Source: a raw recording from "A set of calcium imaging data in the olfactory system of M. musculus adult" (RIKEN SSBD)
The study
In vivo two-photon GCaMP imaging of the adult mouse olfactory system (sensory neurons, their axon terminals in glomeruli, and mitral/tufted cells), comparing activity during nasal airflow and during odors at several dilutions.

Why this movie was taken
It is one trial of a concentration series that also has blanks and acetophenone-labelled mixtures. A tracheotomized mouse receives artificial sniffing (inferred, one cycle per 0.6 s) and a mixture containing guaiacol, 1:900 (inferred from the file label; proportions unknown). GCaMP3 reports calcium in mitral/tufted cells, inferred to be dendrites in glomeruli. Both panels show the same 509 x 24 µm strip, 0.66 µm per pixel. Top: fluorescence in gray, fixed contrast, lightly smoothed. Bottom: dF/F against the mean of 48-53 s, 4 µm blur: black no change, red +30%, yellow +80%, white +150% or more, blue -25%, cyan -50%. There are 207 frames, 0.106 s apart, each the mean of 3 scans, covering 48.0-69.8 s of a 73 s recording. Stimulus times are not recorded; odor onset at about 55 s is inferred from other sampled trials. Motion, bleaching and detector offset are uncorrected. The strip is narrow and no breathing trace is supplied.

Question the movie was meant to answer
Does calcium signal along the strip change during the odor trial, and if so where, when and in which direction?

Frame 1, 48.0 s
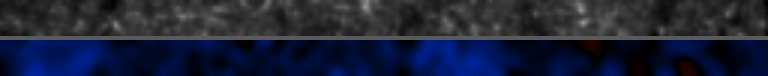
Mitral and tufted cells, the output neurons of the olfactory bulb, send apical dendrites into glomeruli, where each tuft receives glutamate from sensory axons that share one odorant receptor. Local periglomerular and short-axon cells, together with granule cells deeper in the bulb, inhibit these output cells, so an odor can raise or lower their firing. GCaMP3 in the output cells follows calcium entering with spikes and synaptic depolarization, smoothed by slow indicator decay. In other work, airflow alone drives about half of glomeruli at the sensory axons and about 80% at mitral cell dendrites, partly because olfactory sensory neurons respond to mechanical stimulation (PMC13116878). The experiment asks how a guaiacol-containing mixture changes activity already paced by the artificial sniff.

The odor has probably not arrived, so this is the airflow-only state. The mottled resting fluorescence fits densely packed dendrites, and dim bands about 80-115 µm apart are candidate glomerular borders, though resting texture alone cannot confirm them. Calcium signal lies slightly below its 48-53 s mean along most of the strip, most clearly in two broad patches, each several tens of micrometres wide, with only tiny spots above it. Those patches may be glomeruli caught in the trough between sniff-driven calcium rises. One frame cannot separate that from tissue motion or noise; a dip recurring about every 0.6 s would support it.

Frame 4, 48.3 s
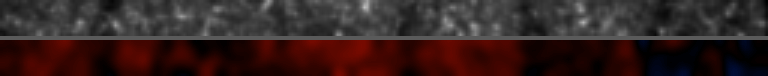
Dendrites along most of the strip take on calcium within about 0.2-0.3 s, probably as one artificial inhalation drives sensory axons to release glutamate onto the mitral/tufted tufts. Signal climbs from below its mean to modestly above it, within baseline rhythm rather than an odor response. The two patches that were lowest at 48.0 s are among the clearest risers, which supports the idea that they were in a trough.

The rise is not simultaneous. The end farthest from the first patch is already up at 48.1 s and back near its mean by 48.3 s, while dendrites in the middle, just short of the second patch, lag and are still rising. Those between the middle and the first patch have already begun to ease. Glomeruli may therefore follow the airflow at different phases, as other work finds, through differences in sensory input timing and local inhibition. The dendrites' texture stays in place, arguing against a large sideways shift, but movement in depth could add to this. It is only about half a cycle, so rhythmicity remains unproven.

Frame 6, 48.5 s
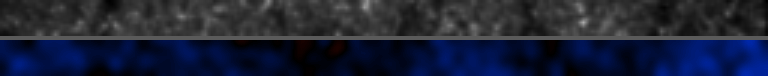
Calcium signal falls in mitral/tufted dendrites along nearly the whole strip, probably because the sniff-driven glutamate input has ended and pumps and exchangers are clearing calcium, perhaps helped by local inhibition. Signal drops from modestly above its mean to slightly below it in about 0.2 s. The end that peaked early falls first, already clearly low at 48.4 s and now lowest, while dendrites in the middle stay raised longest and are only now near their mean. This order matches the earlier rise, fitting glomeruli at different phases of the airflow cycle.

Low signal returns about 0.5 s after the first dip, near the inferred 0.6 s cycle, but one cycle does not establish a rhythm. The fall is within GCaMP3's reach: in beating heart cells it decays in roughly 220 ms (PMC4630588), and these swings are only about 10%. Dendritic texture also holds its place and pattern through the fall, so sideways movement is not needed to explain it. Movement in depth remains possible, although in a tracheotomized mouse the animal's own breathing need not follow the artificial sniff.

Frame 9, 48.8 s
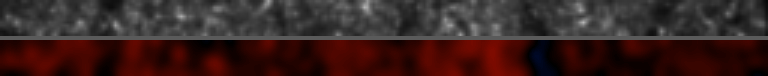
Mitral/tufted dendrites enter a second calcium rise, probably driven by the next artificial inhalation and still within the pre-odor rhythm. The early-leading end again goes first, back near its mean at 48.6 s and clearly above it at 48.7 s. The opposite end also rises at 48.7 s, while dendrites in the middle follow at 48.8 s, by which time the leading end has begun to ease. This rise follows the last by roughly 0.5-0.6 s and largely repeats its order, strengthening the case for sniff-locked activity with local phase differences, though two cycles remain few.

A patch about 75 µm wide, between the middle and the leading end, makes the largest swing, from about 13% below its mean at 48.6 s to about 12% above it at 48.8 s. That width suits one glomerulus, whose median effective diameter in mouse is about 78 µm (PMC12686850), and the dim gap beside it, almost unchanged in this rise, may be its border. Dendritic texture stays in place, and GCaMP3 can rise this fast, within tens of milliseconds in beating heart cells (PMC4630588), so calcium entry can account for the swing; rhythmic movement in depth could still contribute.

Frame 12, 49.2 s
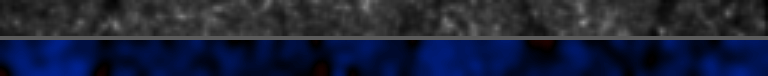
Mitral/tufted dendrites lose calcium signal along almost the whole strip as the second sniff-driven rise ends, probably because sensory input pauses while pumps and exchangers clear calcium. The leading end drops below its mean at 49.0 s, is lowest at 49.1 s and starts to ease by 49.2 s. The opposite end follows, and dendrites in the middle stay raised longest.

Troughs have now come near 48.0, 48.6 and 49.2 s, matching the inferred 0.6 s sniff and supporting the recurring dip predicted in the first note. The two patches lowest at 48.0 s, including the one about 75 µm wide, are again among the lowest, so each region seems to keep its own phase, as separate glomeruli would.

Bright dendritic spots dim in place. The dim gap beside that patch barely changes, swinging only a few percent and in the same direction as the patch, as expected of a border with few responsive dendrites. This remains the presumed pre-odor rhythm.

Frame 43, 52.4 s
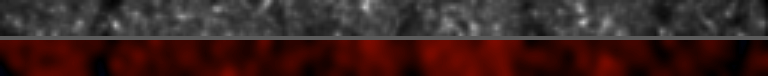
Mitral/tufted dendrites keep the same airflow-paced rhythm, with no sustained calcium rise or fall, so the odor has probably still not arrived. The change from slightly below the mean at 49.2 s to modestly above it at 52.4 s is only a different point in the cycle. Peaks near 51.3, 51.8 and 52.4 s, with troughs near 51.6 and 52.1 s, keep the spacing at 0.60 s, matching the inferred sniff, and the swings are similar to the earlier ones.

The leading end still rises and falls first, about 0.1 s ahead of most of the strip, and dendrites in the middle still follow last, about 0.06 s behind it. About five cycles on, this persistent order favours stable local phases, as glomeruli with different sensory input and inhibition would show. The same order appears in a no-odor trial of this series. Tissue moving in depth as a wave with each sniff could mimic it, but the dendrites move sideways by only hundredths of a micrometre with the cycle.

The patch about 75 µm wide again swings strongly, and the dim gap beside it again changes weakly and with its neighbours.

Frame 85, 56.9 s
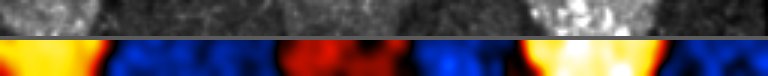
The odor has evidently reached the nose, and the shared airflow rhythm has split into distinct responses by territory: excited, suppressed, or excited then suppressed. Sharp edges about 75-120 µm apart, falling on the dim bands of the resting image, now suggest separate glomeruli.

Four territories take on calcium together at about 55.3 s. Mitral/tufted dendrites at the end opposite the leading one pass +100% by 55.5 s and are still near +80% now. The middle, the 75 µm patch and the leading end peak near +60, +60 and +40%; the middle keeps pulsing as it declines, while the other two fall below baseline by 56.5-56.8 s, as adapting sensory input or delayed inhibition could produce. The middle's neighbours stay about 7-15% below baseline from 55.3 s, with a weakened rhythm, so this is more than a trough. Local inhibition could do this, but imaging of glutamate in other glomeruli found suppressed output cells nearly always receive less glutamate (PMC8059884).

The territory between the patch and the leading end stays near baseline until 55.8 s, then surges past +100%, peaking near +140% at 56.8 s. Its delay is about 0.6 s, one artificial sniff, as if its receptors needed a second inhalation of odor. Opposite signs across fixed borders argue against movement. A no-odor trial of this series shows only a brief rise of up to about 25% at this time, so most of the split is odor-driven, though guaiacol's own share is unknown.

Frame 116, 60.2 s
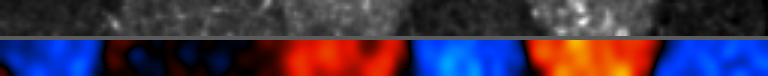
The excited glomeruli have parted ways, and inhibition or loss of input now dominates three territories. Dendrites at the end opposite the leading one have fallen from about +80% through baseline near 58.4 s to roughly 20% below it. Falling below the starting level suggests more than calcium clearance, probably sensory adaptation, perhaps with delayed inhibition. The strongly driven territory beside the leading end has weakened but still rises with each sniff, between about +50% and +90%, so its input persists.

The middle is still excited but declining slowly, its pulses falling from about +40% to +30%. Its neighbours have climbed from suppression back to around baseline at each peak. The odor has also shifted timing. The neighbours keep their pre-odor phase, but the middle, which used to follow them, now peaks about 0.1 s before them, while the strong territory now peaks nearly 0.2 s after them, near 59.2 and 59.8 s. Middle and strong territory are thus almost half a cycle apart. Such opposite shifts suggest that odor changes when each glomerulus fires within a sniff, not only how much.

The 75 µm patch and both ends have sunk lower and nearly lost their rhythm, as if their airflow-driven input were blocked. Whole-tissue movement should still modulate their remaining fluorescence, so its near absence supports a neural origin for the earlier swings. Bleaching may deepen the dips but cannot explain the opposite changes.

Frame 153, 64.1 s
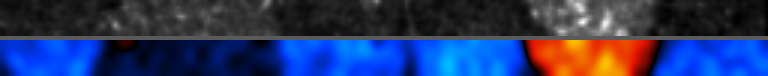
Near 61 s the system changes state, and four of the six territories are now silent-looking. Mitral/tufted dendrites in the middle change most: after a last pulse of nearly +30% at 60.8 s they fall within about 1 s to 20% below baseline, reach 25-28% below by now, and lose almost all rhythm. Their neighbours dip too, to about 15% below baseline near 61.7 s, and the strong territory drops from pulses of about +75% to between +25% and +50%. These linked falls probably mark the end of odor delivery, about 6 s after it began: two other odor trials of this series show the middle collapsing at about the same time, and a no-odor trial steps down slightly. The middle's excitation would then have needed odor, leaving adapted sensory axons or inhibition to hold it low.

The 75 µm patch and both ends stay flat. These steady levels suggest a floor in each, where cells lose the ongoing airflow-driven calcium included in their baseline.

The strong territory still pulses, peaking near 63.4 and 64.0 s. The middle's neighbours regain their pulses around or just below baseline, peaking near 63.2 and 63.9 s, so the strong territory still follows them by nearly 0.2 s. Their rhythm shows that airflow has not stopped, while this patchwork again argues against bleaching or whole-tissue movement as the main cause.

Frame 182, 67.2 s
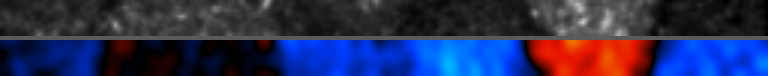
The end of the strip opposite the leading one is coming back under airflow control. From about 64.3 s its mitral/tufted dendrites begin to pulse again, rising from flat at about 25% below baseline to swinging between roughly 10% below it and slightly above, with peaks near 66.1 and 66.7 s. The neighbours toward the middle have also strengthened, now reaching about +15% near 66.2 and 66.8 s. The middle shows weak pulses again, between about 13% and 24% below baseline, whereas the 75 µm patch and leading end remain low and nearly flat.

Sensory axons recovering from adaptation, or fading inhibition, as odor clears, could explain this staggered return; bleaching could not reverse it.

The strongly driven territory stays between about +25% and +55%, peaking near 66.4 and 67.0 s. It still follows its pulsing neighbours by nearly 0.2 s, about three tenths of a cycle, as it has since the odor response began. Before odor it pulsed in step with them and by only a few percent, so keeping a large, delayed rhythm suggests that some odor still reaches its receptors with each sniff.

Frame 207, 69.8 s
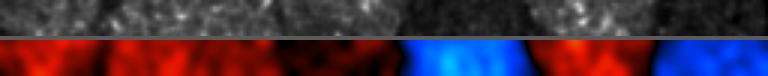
The airflow rhythm is now restored in half the strip, as mitral/tufted dendrites in the middle join the recovery of the end opposite the leading one and its neighbours. The middle has climbed from about 20% below baseline to swinging between roughly 10% below and about 5% above. The recovered end and its neighbours peak near +15-25% at 68.6, 69.2 and 69.8 s and fall only to about baseline between sniffs, possibly a slight rebound. The end rises first and the middle last, their order before odor. The middle has therefore lost its odor-time lead over its neighbours, so the same local phases probably returned with airflow-driven sensory input.

The strongly driven territory keeps easing, now about +15-40%, and still peaks later, near 68.7 and 69.4 s. The leading end remains 20-25% below baseline but shows the first faint pulses, a few percent high near 68.4, 69.0 and 69.6 s, ahead of the rest as before odor. Only the 75 µm patch stays flat, about a third below baseline. Such uneven recovery favours glomerulus-specific adaptation or inhibition over one bulb-wide brake, though lingering odor could contribute. A no-odor trial of this series keeps its rhythm in all six territories, so the lasting changes belong to the odor trial; guaiacol's share within the mixture stays unknown.

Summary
Mitral/tufted dendrites take glutamate from sensory axons in glomeruli, while local interneurons inhibit them; GCaMP3 reports the net calcium. From 48.0 to about 55 s, calcium signal rose and fell every 0.60 s along the strip, matching the inferred sniff, with one end leading and the middle last (48.0, 48.8, 52.4 s).

At 55.3 s this shared rhythm split among six territories, probably glomeruli. The end opposite the leading one exceeded +100% while its neighbours dipped. The territory beside the leading end surged one sniff later, from 55.8 s, peaked near 56.8 s at about +140%, and decayed slowly. The 75 µm patch and leading end rose, then sank below baseline by 56.8 s and stayed there. The opposite end crossed into suppression near 58.4 s. The middle stayed excited until about 60.8 s, then collapsed below baseline as its neighbours dipped and the strong territory weakened, probably as odor ended. Rhythm then returned to the opposite end, the middle and, faintly, the leading end by 69.8 s. Sensory adaptation, inhibition or both could underlie the suppression.

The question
Yes, calcium signal changes, and the movie shows clearly where, when and in which direction. Frames at 48.0-52.4 s show only a modest rhythm. From 55.3-55.9 s, one territory rises and stays raised to the end (about +15-40%). Two rise briefly, then stay roughly 20-35% below baseline, and three change reversibly. The 64.1 s frame shows the contrast best; 69.8 s shows partial recovery. Opposite signs across fixed borders argue against bleaching or whole-tissue movement. A no-odor trial of this series keeps the rhythm in all six territories, with only a brief rise of up to about 25% near 55-56 s and a small step down near 61 s.

Attribution is only partial. Odor timing is inferred, and guaiacol is one component of a mixture, so its own share is unknown. Sizes of rises and dips may be misestimated because detector offset is uncorrected.

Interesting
1. Suppressed territories nearly lose their sniff rhythm; the 75 µm patch falls from swings of about 11% either side of its mean to a few tenths of a percent. Odor may shut off airflow-driven input. In other glomeruli, suppressed output cells nearly always showed reduced glutamate too (PMC8059884), which favours less excitation over direct inhibition. The loss is clear; the cause here is not. Imaging glutamate release or axon calcium in these glomeruli, with and without GABA receptor blockers, would test it.

2. Odor shifts local timing in opposite directions. Relative to neighbours that keep their phase, the middle advances from about 0.06 s behind to 0.1 s ahead, then returns after odor; the strong territory slips from in step to nearly 0.2 s behind and stays there. Two other odor trials repeat both shifts during odor and the blank shows neither, so confidence is fairly high despite few frames per cycle. Odor may retime each glomerulus through its sensory input or inhibition. Faster imaging of axons and dendrites with a recorded airflow trace would test it.

3. Three territories change together near 61 s, about 6 s after onset, yet recover at different times. This suggests a shared odor offset followed by glomerulus-specific adaptation or inhibition. The middle collapses at about the same time in two other odor trials, but valve times are not recorded. Varying odor duration, with recorded valve times and longer recordings, would show whether collapse and recovery follow odor offset.

